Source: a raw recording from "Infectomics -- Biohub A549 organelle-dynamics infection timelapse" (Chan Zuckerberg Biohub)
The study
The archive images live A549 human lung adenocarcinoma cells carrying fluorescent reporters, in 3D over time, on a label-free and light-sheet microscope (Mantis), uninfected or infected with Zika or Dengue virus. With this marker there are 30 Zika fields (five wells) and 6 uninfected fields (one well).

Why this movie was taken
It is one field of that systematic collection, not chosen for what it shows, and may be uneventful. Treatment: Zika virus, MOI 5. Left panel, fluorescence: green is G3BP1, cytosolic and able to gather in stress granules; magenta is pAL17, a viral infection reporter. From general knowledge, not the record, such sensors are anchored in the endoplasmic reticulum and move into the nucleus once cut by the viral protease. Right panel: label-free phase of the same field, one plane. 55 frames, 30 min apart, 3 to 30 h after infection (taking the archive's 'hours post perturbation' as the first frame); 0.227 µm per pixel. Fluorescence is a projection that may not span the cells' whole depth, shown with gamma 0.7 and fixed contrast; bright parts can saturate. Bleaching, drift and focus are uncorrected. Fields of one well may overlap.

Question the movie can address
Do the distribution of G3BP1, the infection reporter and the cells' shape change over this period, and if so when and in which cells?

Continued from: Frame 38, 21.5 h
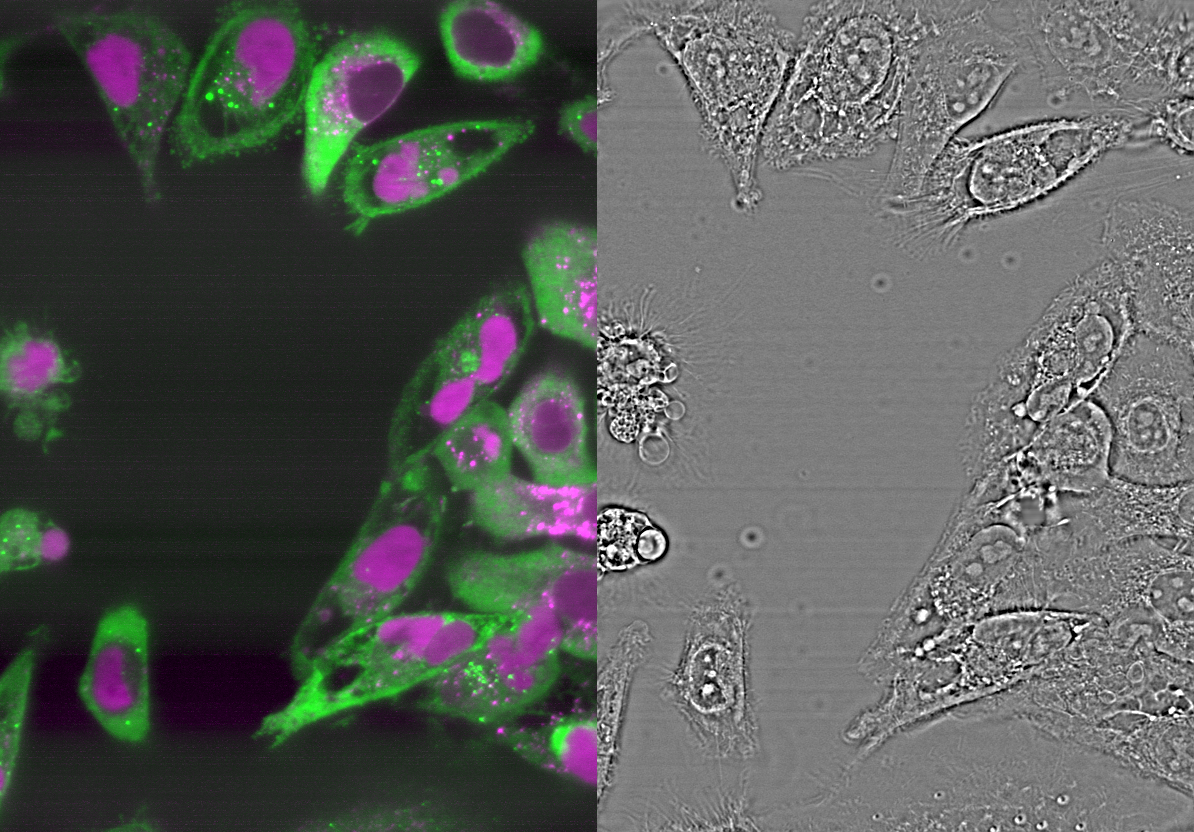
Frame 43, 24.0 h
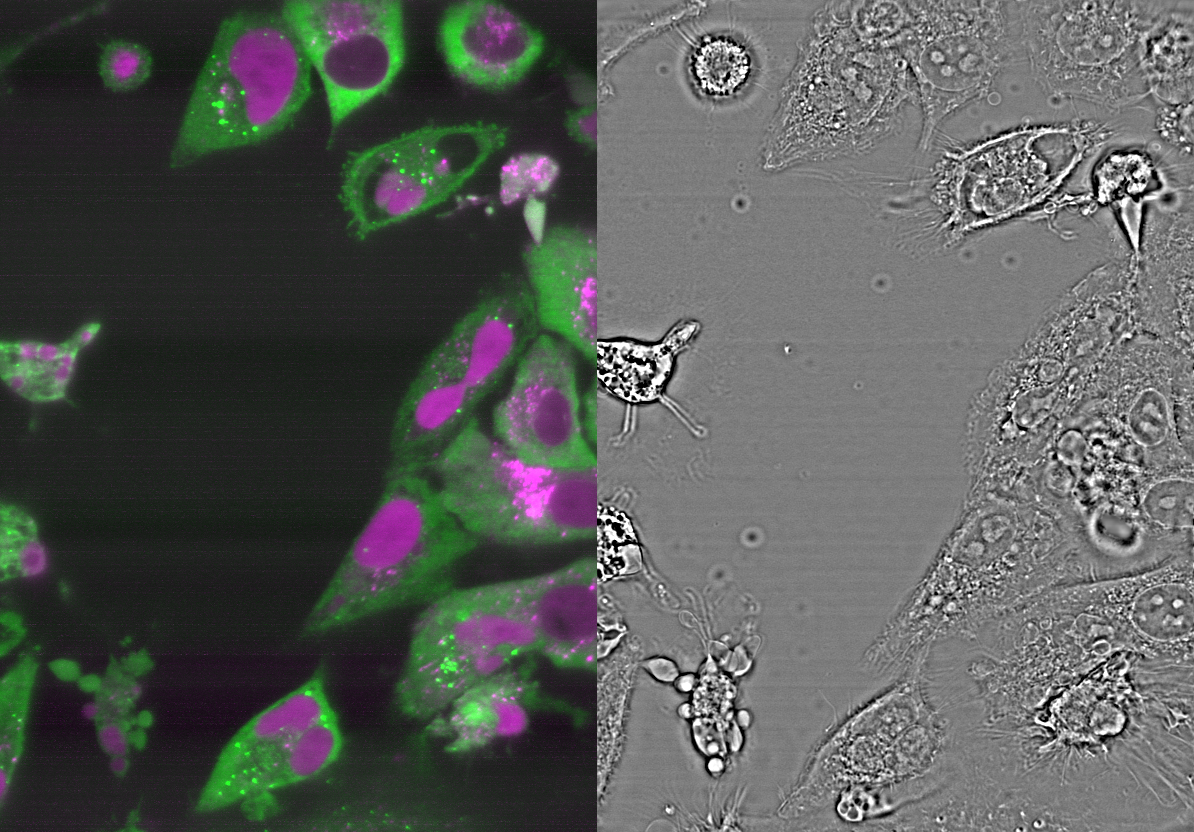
Death is now spreading through granule-bearing or pAL17-bright cells. The lower-left spindle cell rounds at 22.0 h and blebs by 22.5 h, when the tapered top cell has also collapsed into blebs, later compacting. In the upper-left cell, pAL17 splits among several bodies by 22.0 h. This suggests nuclear fragmentation and strengthens apoptosis, without proving it. A blebbing corpse also appears at the upper right, possibly the cell that left view. The vacuolating cell below the divided daughter breaks into blebs by 22.0 h, leaving debris over its neighbours. By 24.0 h a lower-right cell with a G3BP1 cap beside its nucleus contracts to a crumpled body on retraction fibres.

The binucleate cell recovers its shape. It contracts with beaded margins at 22.0 h, smooths, then respreads by 23.0 h with scattered granules. Its paired nuclei favour failed cytokinesis. The older divided daughter again trades its perinuclear G3BP1 patch for scattered granules by 22.5 h, yet survives. pAL17-dark cells remain intact.

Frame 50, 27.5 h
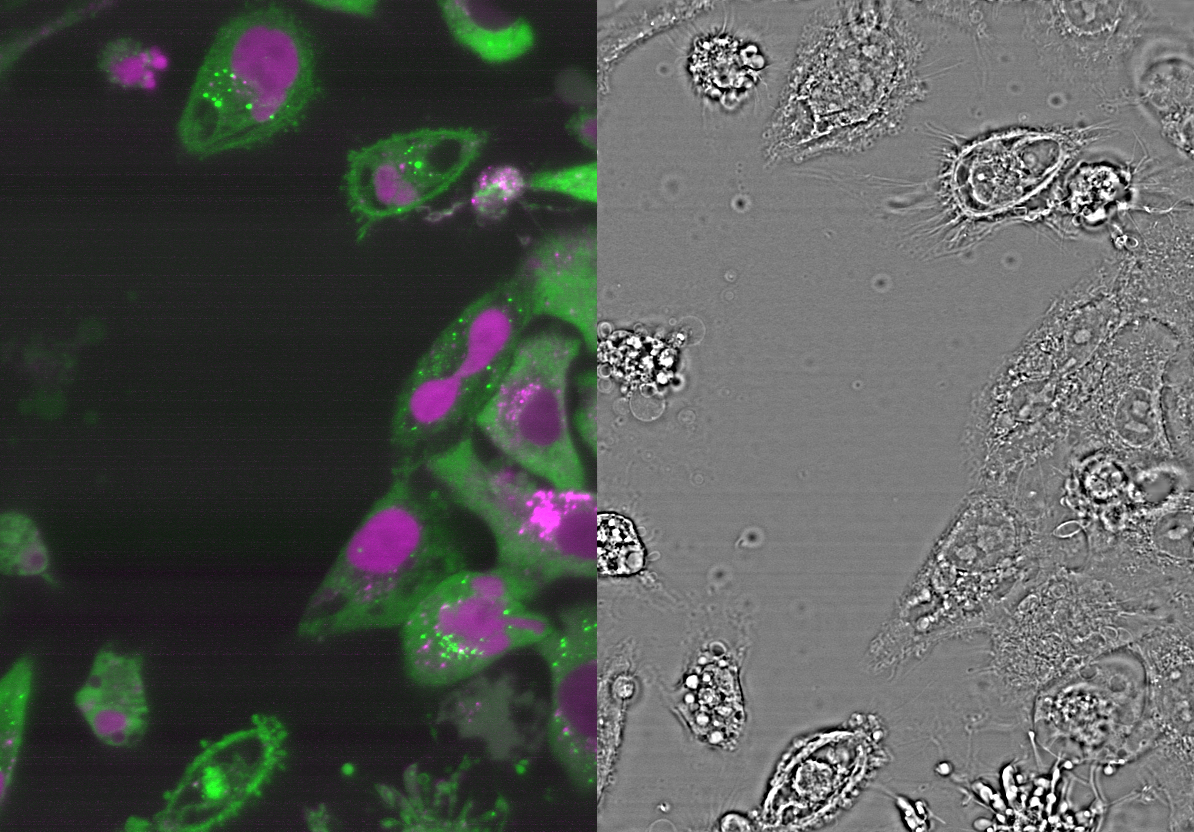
Several dying cells now lyse. The lower-right cell that had crumpled by 24.0 h smooths into a disc by 24.5 h, then dims. By 26.5 h it is a G3BP1 ghost without a distinct pAL17 nucleus, inside a clear, swollen membrane. The upper-left corpse loses most of both markers between 24.5 and 25.0 h while granular remains persist, probably secondary necrosis after apoptosis. Leakage through a ruptured membrane would explain both.

The large flat cell, granule-bearing since about 13 h, also dies: its wide thin sheet is still spread at 26.0 h, has collapsed into blebs on retraction fibres by 26.5 h, and sends out finger-like protrusions by 27.5 h.

The binucleate cell contracts again with beaded margins by 24.5 h and gathers G3BP1 into a central mass by 26.0 h. Its nuclear pAL17 is not visible at 26.5–27.5 h, but its body holds together, so the nuclei may simply lie outside the projection.

The older divided daughter again exchanges a perinuclear G3BP1 patch for scattered granules by 26.5 h, supporting reversible redistribution. Its sister, tapered and pAL17-bright, survives with only sparse, transient puncta, so reporter cleavage alone does not predict prompt death. Most pAL17-dark cells stay smooth, but one at the lower right forms G3BP1 granules by 27.5 h, so condensation can occur without clear reporter gain.

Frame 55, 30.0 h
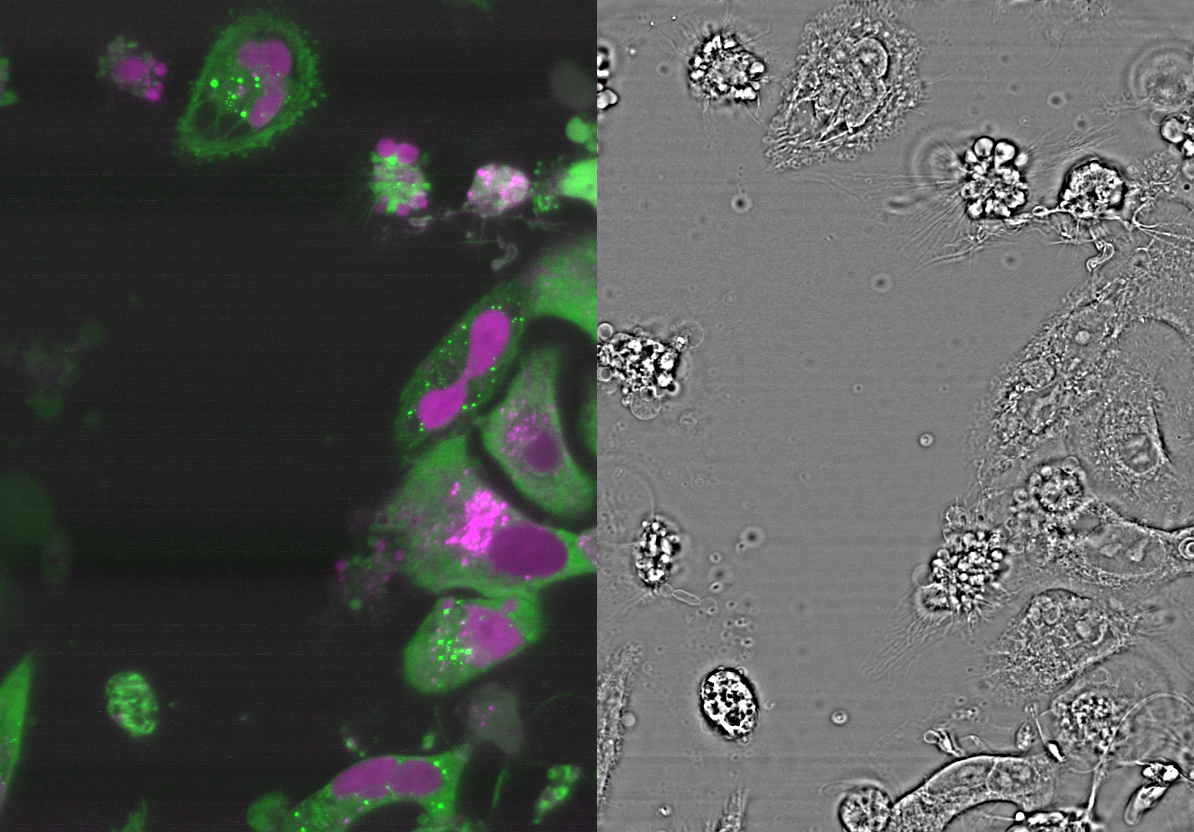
Death reaches the first cell to show reporter gain. The second cell, pAL17-bright in the nucleus since about 7.5 h and carrying condensed G3BP1 since 11.0 h, is still an intact oval with beaded margins at 29.5 h and is a cluster of blebs by 30.0 h. pAL17 now sits in several blebs, suggesting nuclear breakup and apoptosis. It thus lived about 22 h after clear nuclear gain.

The divided daughter's tapered sister is spread at 28.0 h, collapses by 28.5 h and blebs by 29.0 h, then fades, probably losing its contents. It showed only sparse, transient puncta, so stable granules are not required for death. A pAL17-dark neighbour spreads into the vacated space, and the granules in the lower-right pAL17-dark cell dissolve by about 29.0 h without harm.

The binucleate cell respreads from 28.0 h: paired pAL17-bright nuclei reappear, and its G3BP1 mass gives way to scattered granules. Beaded contraction can therefore be reversed.

The older divided daughter also survives with granules, as does the cell that bordered the large flat cell, granule-bearing since 11.0 h. Overall, clear nuclear pAL17 gain and G3BP1 changes mostly precede death, but the delay varies and neither proves the cause.

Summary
In a productive Zika infection, viral RNA is translated at the ER. NS2B-NS3 made there should release pAL17 into the nucleus, while RNA sensing can stall translation or activate RNase L and condense G3BP1. Early on the cells keep G3BP1 smooth, migrate, probably take up fluid and divide (6.0–6.5 h). Nuclear pAL17 gain starts at 7.0 h in the second cell and follows within hours in its upper neighbour, the lower-left cells and the upper-left cell (8–11 h), as perinuclear signal fades. G3BP1 first condenses at 11–12 h, as scattered granules or a body beside the nucleus. From 12.5 h some cells open large cleared compartments, some of them reversible. The first death seen comes at 14 h. Many pAL17-bright cells then collapse and bleb, mainly after 20 h, and some corpses later lose their contents, probably by lysis. The second cell itself dies at 30.0 h. The divided daughter, the second cell's upper neighbour, the binucleate cell and a granule-bearing lower-right cell still survive. Most pAL17-dark cells stay smooth and spread, and one divided at 18.5 h.

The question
Largely answered. All three readouts change, at different times in different cells. Nuclear pAL17 comes first in the cells that could be followed: in the second cell it exceeds the cytosol by 7.5 h, about 3.5 h before G3BP1 gathers, and in the arc-edged cell it has clearly risen by 11.0 h, before its granules at 11.5 h and death at 14 h. One pAL17-dark cell formed transient granules at 27.5–28.0 h, so the order is not universal. Shape failure starts at 14 h and dominates by 30.0 h, mostly in pAL17-bright or granule-bearing cells. In two uninfected fields of the same experiment most nuclei stay dark, with no comparable granules or wave of death, while a field from a second Zika well repeats the sequence. This supports infection as the cause, but the two control fields overlap and come from one well, and no viral stain shows which cells are infected.

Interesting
1. The divided daughter repeatedly exchanges a perinuclear G3BP1 patch for scattered granules (17.5–26.5 h). G3BP1 may shuttle between viral replication sites and granules; in A549 cells these could be RNase L-dependent bodies rather than stress granules (PMC10830107). The exchange is fairly certain, the identities are not. Test: fast imaging, then double-stranded RNA, NS3 and eIF3 staining, with and without PKR or RNase L.

2. Some cells keep pAL17-dark nuclei to 30 h, although at an effective MOI of 5 fewer than 1% should escape by chance. They may resist infection, be infected late, or the effective dose may be lower. Their state is clear, the cause unknown. Test: stain viral RNA and envelope protein in tracked cells, and block interferon signalling.

3. Time from reporter gain to death varies widely: under 5 h in the arc-edged cell, about 22 h in the second cell. The divided daughter outlives the sister born with it at 6.0 h, although both nuclei became pAL17-bright. The timing is clear; whether viral load, RNA sensing or cell state sets it is a guess. Test: track many sister pairs with a caspase reporter and count viral RNA afterwards.

